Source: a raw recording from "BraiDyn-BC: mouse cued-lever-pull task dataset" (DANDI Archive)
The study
Water-restricted, head-fixed mice (25 in all) were trained over 15 sessions to pull a lever with the right forelimb within 1 s of a tone and hold it for water, to relate cortex-wide activity to movement and learning.

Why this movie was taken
It is one of many routine recordings, not chosen for its content. Female VGluT1-Cre::Ai162 mouse, 173 days old, awake, training day 13 (45 of 68 trials rewarded). GCaMP6s in excitatory neurons reports population calcium, not single cells, through intact skull. Olfactory bulbs top, visual cortex bottom, left hemisphere left. Left panel: blue-excited fluorescence, fixed contrast. Right panel: blue minus violet dF/F, each pixel against its 25th percentile in this clip, -6.4% (black) to +36.5% (white); some blood-flow signal remains on vessels. Excerpt of 59.4 s, 199 frames, 9 raw frames averaged each (about 0.3 s). No scale. Tones (0.2 s): 3.9, 41.9, 56.4 s (successful pulls); 22.5, 36.6 s (pulls too short). Water: 4.3, 42.2, 57.0 s. Longest pulls: 4.1-8.5, 42.1-45.8, 56.9-59.4 s; many brief pulls between. Licking accompanies most pulls.

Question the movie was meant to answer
Where and when does dorsal cortical activity change, if at all, around tones, pulls, licks and water, and in the intervals between them?

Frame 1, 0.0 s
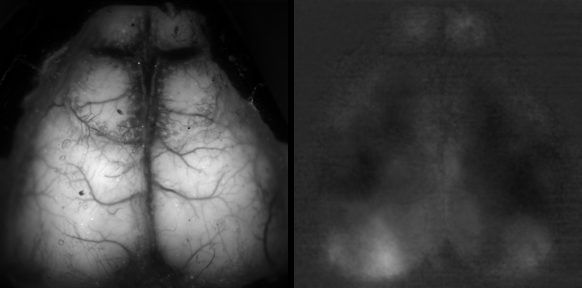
Across the dorsal cortex of this awake mouse, excitatory neurons carry GCaMP6s, which brightens when calcium enters as they fire. Each patch pools cell bodies, dendrites and axons of many neurons, and the slow indicator stretches brief bursts over several hundred milliseconds or more. Both hemispheres lie open to view through the skull, from frontal motor areas through somatosensory cortex to retrosplenial cortex at the midline and visual cortex behind, with the olfactory bulbs in front. In other work, tone-cued forelimb movements engage contralateral motor and somatosensory cortex, here the left, while licking and arousal recruit frontal and wider areas on both sides. The experiment asks which of these are active around tone, pull and water, and what the cortex does between them.

Now, about 4 s before the first tone, activity is local rather than cortex-wide. Posterior left visual cortex is well above its low reference level, its right counterpart only weakly so; this may be spontaneous or driven by vision through the right eye. The olfactory bulbs and medial retrosplenial cortex are slightly raised. Motor and lateral somatosensory cortex sit at or below reference on both sides, so the movement network is probably quiet, though residual blood-flow signal could deepen those troughs.

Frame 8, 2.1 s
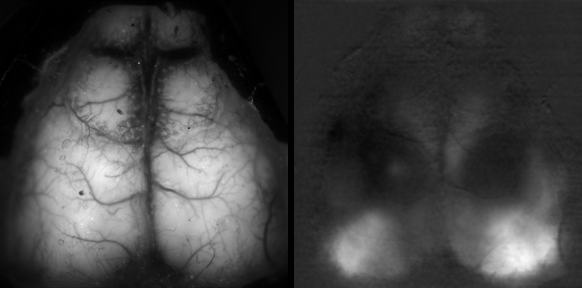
Before any tone or water, the cortex passes through two different activity patterns, so ongoing activity is itself strongly structured. First, excitatory populations in lateral and central somatosensory cortex rise modestly on both sides by 0.6 s, as the mouse makes a brief uncued pull with licking (0.3–0.6 s). The rise outlasts the pull in a compact left medial patch, perhaps hindlimb or trunk cortex, which peaks at 0.9 s. By 1.5 s it has narrowed to that patch and right lateral cortex, probably whisker or face territory, and by 1.8 s it has largely faded.

Right visual cortex, weak at first, meanwhile draws level with the left. At 2.1 s both then surge within one frame, to about +18% on the left and +30% on the right, while a medial frontal strip rises slightly and much of somatosensory cortex stays at or below reference. The right-sided lead reverses the starting asymmetry, which weakens steady right-eye drive as the explanation. A visual event, an eye movement or a shift in arousal could each produce this. No pull or lick is recorded at the surge and body movement is below the session average, so vigorous self-motion is less likely. Faint vessel outlines allow a tiny brain shift, which cannot explain so broad a visual rise.

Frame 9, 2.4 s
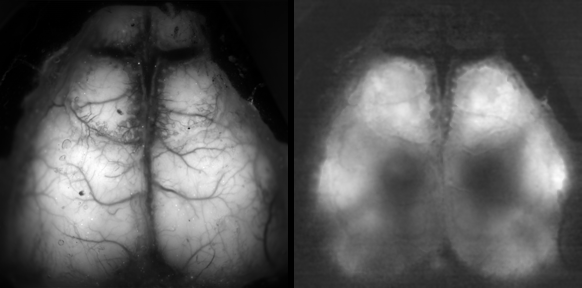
Activity moves from visual cortex to a frontal and lateral network within one frame, still 1.5 s before the first tone. Excitatory populations across frontal motor cortex rise by nearly 30% on both sides, along with far lateral somatosensory cortex, probably face, mouth or whisker territory. Probable hindlimb and trunk cortex between them rises only 4–8%, so this is not a uniform cortex-wide rise.

Lick contacts at 2.6–2.8 s, with no lever pull recorded, make a self-initiated licking bout the likeliest cause; whisking may join in, but nothing here records it. The near symmetry, slightly stronger on the right, suits a midline action and argues against right-forelimb drive. Body movement is below the session average, so a large postural or arousal response is less likely. The faint medial frontal rise at 2.1 s may have been the leading edge.

Visual cortex falls to about half but stays above reference. Because GCaMP6s decays slowly, visual firing probably dropped abruptly, making the earlier surge a brief burst rather than sustained drive.

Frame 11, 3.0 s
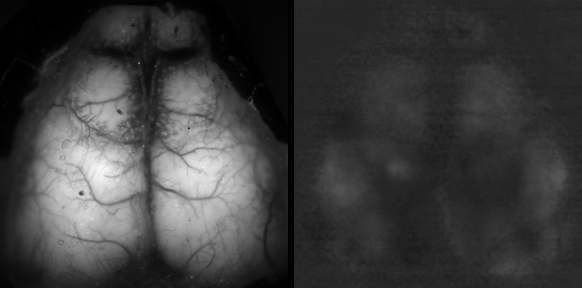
The frontal and orofacial activation ends almost as fast as it began, leaving dorsal cortex near its low reference level about 0.9 s before the first tone. Excitatory populations in motor cortex on both sides lose half their signal by 2.7 s and most of the rest by 3.0 s, while lateral somatosensory cortex retains faint remnants. The recorded lick contacts end at 2.8 s, so the network's input and firing probably stopped with the licking bout. Raw fluorescence dims by as much as the corrected signal, so blood-flow correction did not create the fall. It is nevertheless quick for GCaMP6s; firing may have dropped below its earlier tonic level, or blood inflow may have sharpened it.

The small left medial somatosensory patch seen since 0.9 s, submerged in the burst at 2.4 s, stands out again from 2.7 s with hardly any right counterpart. No pull is recorded then, so it could reflect contact or posture of a right limb, perhaps resting on the lever, or local spontaneous activity.

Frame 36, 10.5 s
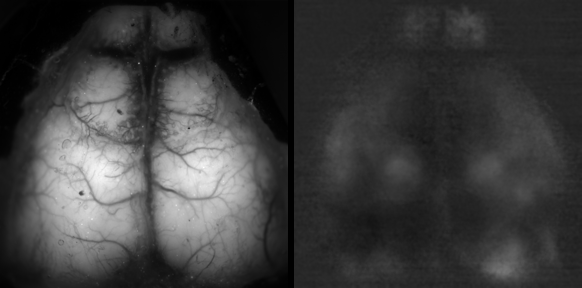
The rewarded pull and hold recruit limb somatosensory cortex on both sides, out of a widespread trough that came first. Frontal and lateral signals sink from 3.3 s and are lowest at 3.6–3.9 s, before the tone could act, while the left medial patch stays slightly above its surroundings. The trough largely overlaps the network active at 2.4 s, so suppression after that burst or residual blood inflow could both contribute; it is already lifting at 4.2 s as the pull begins.

From 4.5 s limb cortex rises, the left first, and by 4.8 s both sides are strong while medial frontal cortex stays low; no frontal burst marks this pull. Left limb cortex remains 14–21% above reference to 8.1 s, too long for decay after one early burst, so limb feedback, effort and bracing probably sustain it. The right side sags to about half the left at 6.6–7.2 s, which fits added right-limb drive, then recovers.

Limb activity weakens after release at 8.5 s but rebounds on both sides at 9.6–10.2 s, after a second brief pull at 9.0–9.5 s, before fading to weak remnants by 10.5 s. Right visual cortex rises by 9.3 s, possibly from vision. The olfactory bulbs stay modestly raised while licking continues to 10.1 s, perhaps with sniffing.

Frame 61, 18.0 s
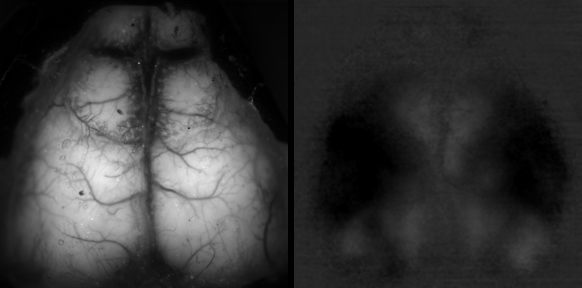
With no tone, water or long hold, excitatory cortex keeps moving through distinct patterns, so the intervals are not a resting state. At 11.7 s left visual cortex, right lateral somatosensory cortex and a medial frontal strip rise while left lateral frontal and somatosensory cortex fall. A brief uncued pull with licking at 12.7–13.5 s accompanies a modest rise over most areas, with limb cortex strongest at 13.5 s on both sides; the sharp midline streak at 12.9 s follows the large venous sinus, so blood contributes there.

At 14.7 s left barrel cortex flares to about 18% with a left frontal focus while limb cortex is low, and by 15.0–15.3 s medial frontal cortex has risen on both sides. Since barrel cortex projects densely to whisker motor cortex (PMC5196025), whisking or right-whisker contact is the likeliest reading. It precedes another brief pull at 15.5 s, after which limb cortex returns at 15.9–16.2 s. The visual lead is on the right from 12.6 to 15.3 s and on the left by 16.2–16.5 s, perhaps with shifting gaze.

By 18.0 s lateral somatosensory cortex on both sides is deeply below reference, while medial frontal and posterior patches stay slightly raised. This medial–lateral opposition resembles 2.1 s. Medial frontal and retrosplenial areas are also coupled in awake rats at rest (PMC3220684). Reduced sensory drive could produce the trough, and residual blood inflow might deepen it.

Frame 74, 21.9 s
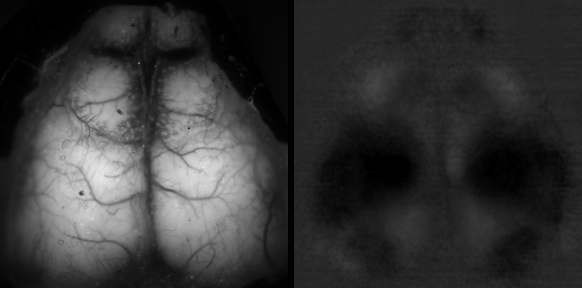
Excitatory cortex breaks out of the trough in a brief, nearly global activation, with no tone or water. Left visual cortex and medial frontal cortex lead at 18.6 s, just before a brief uncued pull with licking (18.8–19.3 s). By 19.2 s both hemispheres are raised, and forelimb and hindlimb cortex peak at 19.5 s, so self-initiated movement probably drives the rise; the midline streak again marks the venous sinus. Activity withdraws medially first: lateral somatosensory and left visual cortex remain raised at 19.8 s, with the olfactory bulbs weakly so, perhaps as licking-related movement or sniffing fades.

At 21.0 s visual cortex surges alone on both sides, to 20–26%, with no pull or lick recorded and little body movement, so a visual event, an eye movement or spontaneous activity is likelier than body motion. By 21.3 s it has halved while retrosplenial and medial frontal cortex rise beside the midline. These subside by 21.9 s as weak anterolateral frontal patches appear, possibly licking-related motor cortex. Somatosensory cortex sinks bilaterally, now including probable limb territory, from reduced drive or residual blood inflow. The tone is still 0.6 s away, so it caused none of this.

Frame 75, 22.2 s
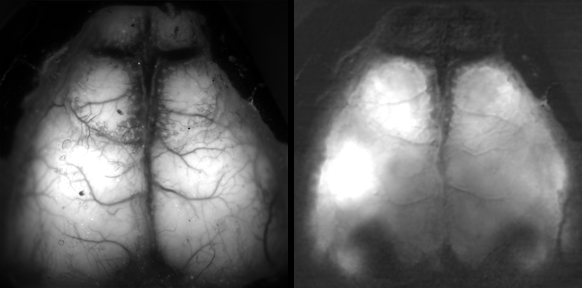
Just before the second tone, excitatory cortex switches within one frame from a somatosensory trough to a strong, left-dominated sensorimotor activation. Left lateral somatosensory cortex, probably barrel (whisker) territory, goes from below reference to beyond the display limit, and raw fluorescence brightens there too. A left frontal motor region rises with it, while the right hemisphere brightens more weakly.

The left bias suggests right-sided input, perhaps whisker contact or a movement of the right face or forelimb. Licking begins at 22.4 s and the lever moves at 22.5 s, so this may be the onset of a movement already under way when the tone sounds. In other work, barrel cortex projects densely to whisker motor cortex, whose inactivation suppresses the start of whisking (PMC5196025), which would fit this pairing. The left medial limb patch rises less than its surroundings, so this differs from the lever-hold pattern. The central parts of both visual areas stay low, arguing against a uniform arousal surge.

The tone comes only at 22.5 s, so it is unlikely to be the cause. Vessel-edged detail suggests that a slight brain shift adds some fine structure, but not the lateralised focus.

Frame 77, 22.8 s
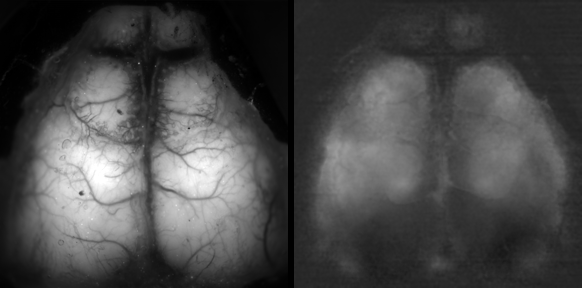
Excitatory cortex leaves the left-dominated burst as the second tone sounds, and its activity shifts toward limb somatosensory cortex on both sides. Left barrel and frontal motor signals fall by 22.5 s and again by 22.8 s, to less than half their peak, with raw fluorescence dimming too, so the drive behind the burst probably stopped around tone onset. The fall is fast for GCaMP6s; blood inflow may have exaggerated it.

Probable hindlimb or trunk cortex loses only about a third of its signal. The left medial patch, darker than its surroundings at 22.2 s, now holds a small focus about as bright as remaining barrel cortex, and a weaker counterpart appears on the right. The short pull lasts from 22.5 to 22.8 s, with licking continuing. As in the first lever hold, limb feedback or bracing could explain the focus.

No broad surge follows the tone, so any tone response is small or masked by the decay. Visual cortex stays near reference; the right olfactory bulb rises slightly, perhaps with sniffing.

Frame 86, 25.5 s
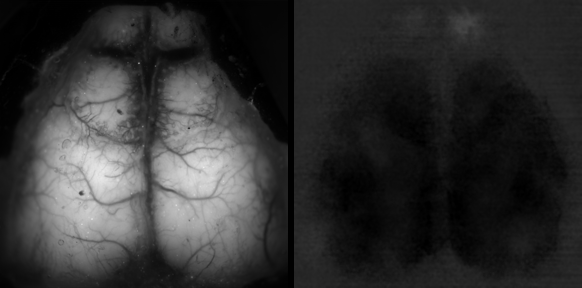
After the second tone and its too-short pull, limb somatosensory cortex stays active for about 2 s, then nearly all of dorsal cortex falls silent together. By 23.4 s activity narrows to probable hindlimb cortex and lateral orofacial territory on both sides, with barrel cortex low between them, as licking continues to 24.1 s. The left focus extends anterolaterally toward probable forelimb cortex by 23.7–24.0 s and reaches twice the right-sided level at 24.3 s. A second brief pull at 24.0 s falls in this rise, so right-forelimb feedback probably drives it, on top of bilateral bracing; indicator decay cannot. The brief midline streak at 24.0 s is venous. By 24.6 s both limb areas are still strong while frontal motor signals have faded.

By 25.2 s visual cortex is deepest below reference and only limb remnants persist; by 25.5 s the trough spans both hemispheres. The olfactory bulbs, raised since 23.4 s and stronger on the right, remain above reference, arguing against an illumination drop. The trough follows the end of recorded pulling and licking by about a second, so loss of movement drive or falling arousal could explain it, and delayed, incompletely corrected blood inflow may deepen it.

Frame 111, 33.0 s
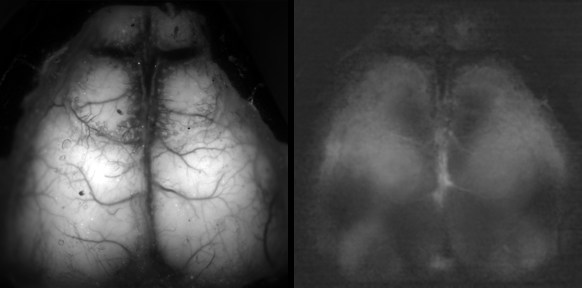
With no tone or water, excitatory cortex recovers from the trough and alternates between opposed configurations, so the cued trial is not needed to evoke them. Right visual cortex rises first, to about 13% at 26.1 s. Limb somatosensory cortex returns on both sides by 26.7 s with two brief uncued pulls and licking (26.6–27.4 s), and by 27.9 s it persists with raised olfactory bulbs. At 29.1–29.4 s limb cortex is low, while barrel and medial frontal cortex are active on both sides. This pairing fits whisking, since barrel and whisker motor cortex are linked in other work (PMC5196025). Limb cortex is weakly active again at 30.3–30.6 s, after a pull at 30.0 s.

Visual cortex then surges on both sides, from about 6% at 31.8 s to 24% on the left and beyond the display limit on the right at 32.1 s, while somatosensory cortex, especially the right, is deeply reduced. No pull or lick is recorded then. At 33.0 s limb, lateral frontal and orofacial territories rise together, after a brief pull at 32.8 s and with licking. The venous streak accompanies limb activity at 26.7 and 33.0 s but not 27.9 s, so blood signal alone cannot explain the limb pattern.

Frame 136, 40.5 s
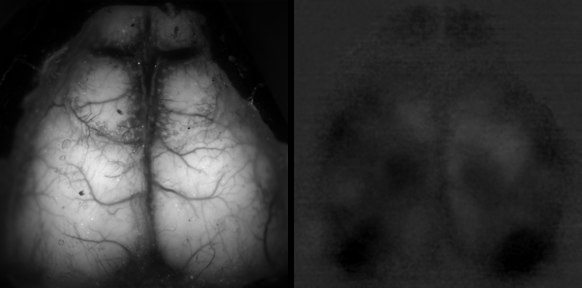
Excitatory cortex keeps alternating between whisker-like and limb-like patterns before the next tone, then shows a broad activation and collapse around the failed pull. At 33.9–34.2 s medial frontal cortex on both sides rises with barrel cortex, stronger on the left, while visual cortex is reduced; this repeats the 29.4 s pairing and supports a whisking-like state. By 35.4 s limb cortex dominates bilaterally with no lever pull or lick recorded, so posture or a limb movement off the lever may drive it. The frontal–barrel pairing returns at 36.3 s.

As the tone starts at 36.6 s that pairing is already fading, and anterolateral frontal, orofacial and visual areas are modestly raised. Instead of a tone-evoked surge, most areas sink to reference by 36.9–37.2 s, leaving right visual and midline cortex raised. With the pull at 37.5–38.2 s and licking, frontal, orofacial, limb and visual cortex become active together, peaking at 38.4 s in orofacial and forelimb territory on both sides; the venous streak shows added blood signal.

Activity shrinks to remnants by 39.3 s, and by 40.5 s visual and left limb cortex are below reference with faint right central activity. Another unrewarded trial thus ends in low activity, now including the olfactory bulbs, perhaps from lower arousal or delayed blood inflow.

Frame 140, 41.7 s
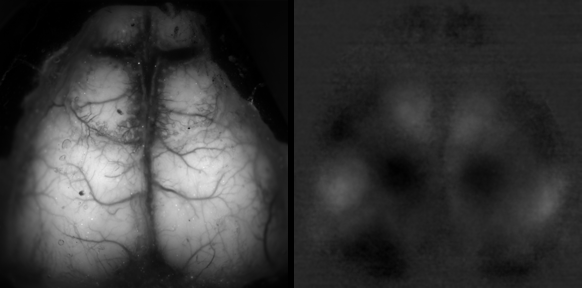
Excitatory cortex moves from a near-silent state into the whisker-like configuration just before the rewarded tone at 41.9 s. Visual cortex recovers to near reference by 41.1 s, while only a weak arc of right central and frontal activity remains. At 41.4 s limb and lateral frontal/orofacial territories drop deeply on both sides, more on the left, as small barrel and medial frontal foci appear. These foci strengthen by 41.7 s, brightest in left barrel cortex, while limb cortex stays low and left visual cortex remains below reference.

This frontal–barrel pairing, like those at 14.7–15.0, 29.4, 34.2 and 36.3 s, begins before the tone, so the tone did not start it. Whisking is the likeliest driver, though the olfactory bulbs stay low, giving no sign of accompanying sniffing. The compact, symmetrical limb troughs follow cortical territory rather than vessels. Body movement is at its lowest level of the clip and no pull or lick is recorded, which supports reduced limb input with the mouse nearly still, though local blood inflow could deepen the troughs.

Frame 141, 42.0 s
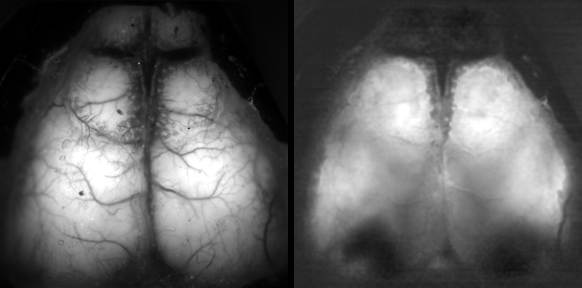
Around the third rewarded tone and pull onset, excitatory cortex switches within one frame from the weak whisker-like pattern to a strong frontal and lateral sensorimotor activation. Motor cortex rises on both sides, strongest where the medial frontal foci stood at 41.7 s, and barrel and orofacial cortex rise with it; raw fluorescence brightens too. Tone-triggered movement preparation, pulling and licking probably combine here, building on activity that had already begun. Tone, pull and water fall within about 0.3 s, so this frame cannot separate them.

The near symmetry argues against right-forelimb drive alone. Limb somatosensory cortex climbs out of its trough but stays below its surroundings, so the limb feedback seen in the first hold has probably not yet built up. Visual cortex and the olfactory bulbs remain low, ruling out a uniform brightening. The first rewarded pull instead began out of a trough that predated its tone, and limb cortex rose without a frontal burst, so success does not require one fixed cortical response.

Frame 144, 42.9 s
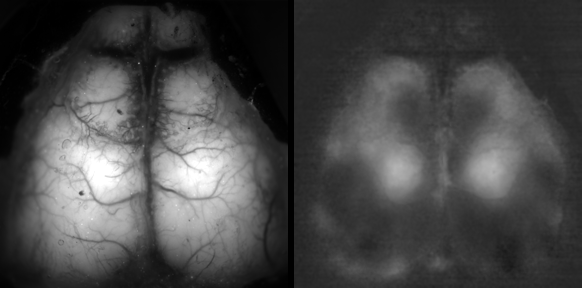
Over the first second of the rewarded hold, excitatory activity passes from the frontal and lateral burst to limb somatosensory cortex. Frontal motor, barrel and orofacial signals fall by 42.3 s, just as water arrives, leaving a more even, moderate level, so water evokes no second broad surge. From 42.6 s probable hindlimb cortex, extending toward forelimb territory, rises on both sides, and by 42.9 s it forms two compact foci. Since limb cortex rises while its neighbours fall, its signal cannot be residual decay. This supports the earlier suggestion that limb feedback builds up after pull onset, and repeats the first hold.

Medial frontal cortex, which led at pull onset, drops most, while anterolateral frontal cortex stays modestly active, probably with licking. Initiation may thus need medial frontal activity only briefly, with feedback, effort and bracing dominating the hold. The limb symmetry again favours posture over right-forelimb drive alone. Visual cortex recovers toward reference.

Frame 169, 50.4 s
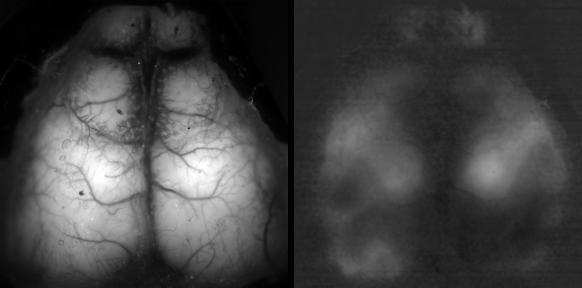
Limb somatosensory cortex stays active through the rewarded hold while the rest of the network withdraws. By 44.1 s frontal motor and orofacial signals have faded and medial frontal cortex is slightly below reference, but both limb foci persist and the olfactory bulbs rise, perhaps with sniffing. Throughout the hold the left focus reaches anterolaterally toward probable forelimb cortex, at 7–9% against 1–4% on the right. As at 6.6 s, this fits right-forelimb load added to bilateral bracing.

Limb activity outlasts release at 45.8 s by about a second, rising slightly at 46.2–46.5 s as licking ends, and is nearly gone by 48.0 s, when lateral frontal and anterior somatosensory cortex fall below reference on both sides. A trough can therefore follow reward too, weakening lack of reward as its explanation.

Visual cortex, led by the left from 47.4 s, surges on both sides at 48.6 s. Barrel and medial frontal cortex join by 48.9 s, limb cortex staying low, just before a brief uncued pull with licking at 49.1–49.5 s. Visual cortex is already fading by 49.2 s, leaving a whisking-like pattern. By 50.4 s limb cortex returns with no further pull, now stronger on the right and extending toward forelimb and face territory, perhaps from left-limb movement or a postural shift.

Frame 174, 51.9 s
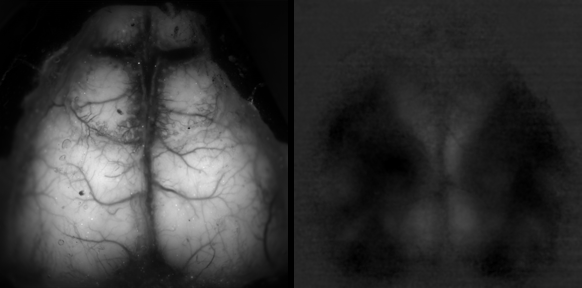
Without a tone, water or long hold, excitatory cortex shuts down from back to front, then restarts along the midline. Limb somatosensory cortex is still active on both sides at 50.7 s, stronger on the right, but fades by 51.0 s as visual cortex drops below reference and the olfactory bulbs quieten. Visual cortex is deeply reduced by 51.3 s while weak limb and anterolateral remnants persist, and by 51.6 s the trough spans both hemispheres. This repeats the order at 25.2–25.5 s, now outside a trial, so neither tone nor failed reward is needed. A movement ending or arousal falling is likelier, with blood inflow perhaps deepening the trough; the last recorded pull and licks ended 2 s earlier, at 49.5 s.

By 51.9 s medial frontal cortex and paired patches in retrosplenial or adjacent medial visual cortex rise modestly, while lateral somatosensory cortex stays low. Earlier examples of this medial–lateral opposition, clearest at 18.0 s, support a recurring network state, probably with reduced sensory drive. The posterior patches flank the midline, so the venous sinus cannot explain them.

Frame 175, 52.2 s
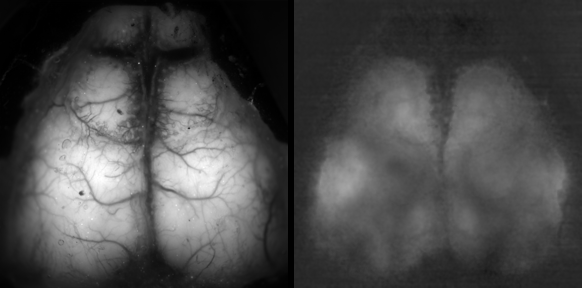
Excitatory cortex bursts out of the medial–lateral opposition within one frame, with no tone or water, into a broad sensorimotor activation. Left barrel cortex, at or below reference at 51.9 s, becomes the strongest site at about 18%, with a weaker right counterpart at the lateral edge. Frontal motor cortex rises on both sides, with a focus on the left, and raw fluorescence brightens by a similar amount. The frontal–barrel pairing and left bias recall 22.2 s. A brief uncued pull and licking are recorded at 52.6 s, within 0.4 s, so this is probably the start of a self-initiated movement, perhaps with whisking or right-sided whisker contact.

Left limb cortex climbs above reference but remains a local low, so limb feedback is not leading. The paired posterior medial patches persist while their surroundings catch up. The olfactory bulbs stay slightly low and the venous sinus brightens no more than its neighbours, which argues against a uniform illumination or blood artefact.

Similar medial-led states preceded broad activation at 2.4 and 18.6 s, so this opposition may be a transition into movement or arousal rather than simple quiet. In other work, motor cortex is inhibited for seconds before self-initiated lever pulls (PMC9671502), which fits a quiet phase that leads into action.

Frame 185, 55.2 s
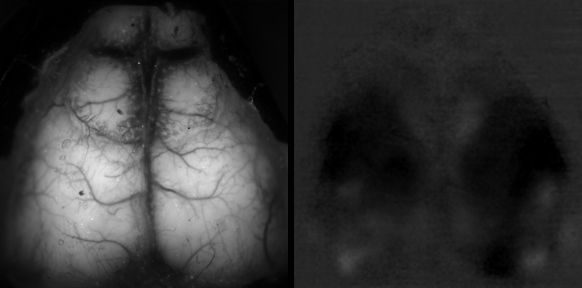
Excitatory activity passes from the frontal–barrel burst to limb somatosensory cortex with no tone or water, repeating the order of the rewarded hold at 42.0–44.1 s. The trigger here is a brief uncued pull with licking (52.6–52.9 s), which ties the sequence to movement rather than to cue or reward. The broad activation peaks at 52.5 s, when right limb cortex, probably hindlimb, is already as bright as barrel and frontal cortex. It remains the strongest site at 52.8 s as the rest fades, and by 53.1 s both limb foci stand out. Frontal motor and barrel cortex are below reference by 53.7 s, while limb signals decline gradually to 54.3 s. On the right this steady fall could be slow indicator decay, so continued limb feedback is possible but not shown. The early right bias suggests left-limb drive or posture rather than the pulling limb alone; the sides are nearly equal by 54.0 s. Raised olfactory bulbs, stronger on the right, may reflect sniffing.

Limb signals nearly vanish by 54.6 s. At 55.2 s, 1.2 s before the tone, lateral and limb cortex are deeply reduced, while medial frontal cortex stays near reference and small patches of visual cortex are slightly raised. The medial–lateral opposition thus also follows movement, perhaps deepened by delayed blood inflow.

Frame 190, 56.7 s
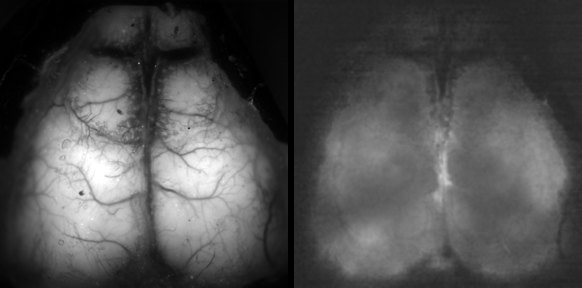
Excitatory cortex builds up from the medial–lateral opposition into a nearly global activation as the third successful tone arrives, and the build-up begins before the tone. Medial frontal foci and right barrel cortex strengthen over 55.5–55.8 s while limb cortex stays deeply reduced. By 56.1 s retrosplenial cortex has joined on both sides with visual cortex, mainly the left, again resembling a whisking-like state, probably with rising arousal. This supports the opposition as a transition into activation, here over about a second rather than one frame.

At 56.4 s, around the tone and a first brief pull with licking (56.4–56.5 s), the activation spreads through frontal and somatosensory cortex, and by 56.7 s it fills most of the limb trough. The hold begins only at 56.9 s and water at 57.0 s, so reward cannot explain it; arousal, movement preparation, the first pull and any tone response may combine. Unlike at 42.0 s, visual cortex participates and frontal motor cortex does not dominate, so successful pulls again start from different cortical states. The bright venous streak shows that blood signal contributes along the midline.

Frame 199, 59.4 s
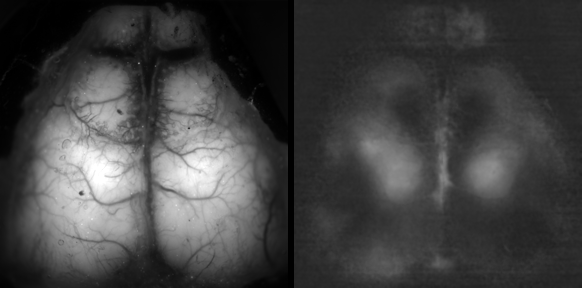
The third rewarded hold draws excitatory cortex out of the global activation and into the limb-dominated pattern of the first two. As the hold begins and water arrives, at 57.0 s, central somatosensory cortex brightens on both sides. By 57.6 s activity forms a band from limb through orofacial to anterolateral frontal cortex, probably combining pulling and the recorded licking, while medial frontal cortex stays comparatively low. Much of this has faded by 58.2 s, but both limb foci strengthen again by 58.8 s as their surroundings dim, so ongoing limb feedback or bracing probably drives them, not indicator decay.

At 59.4 s the left focus still reaches toward probable forelimb cortex, at about 15% against 6% on the right, again fitting right-forelimb load on bilateral posture. The olfactory bulbs rise from 57.6 s, stronger on the right, perhaps with sniffing. The venous streak persists while the limb foci fluctuate, so blood signal alone cannot explain them.

All three holds thus converge on limb cortex from different starting states. Similar activity followed an uncued brief pull at 53–54 s, and limb activity rises and falls with measured body movement across the clip. Movement or posture, rather than tone or reward, therefore probably sets this pattern.

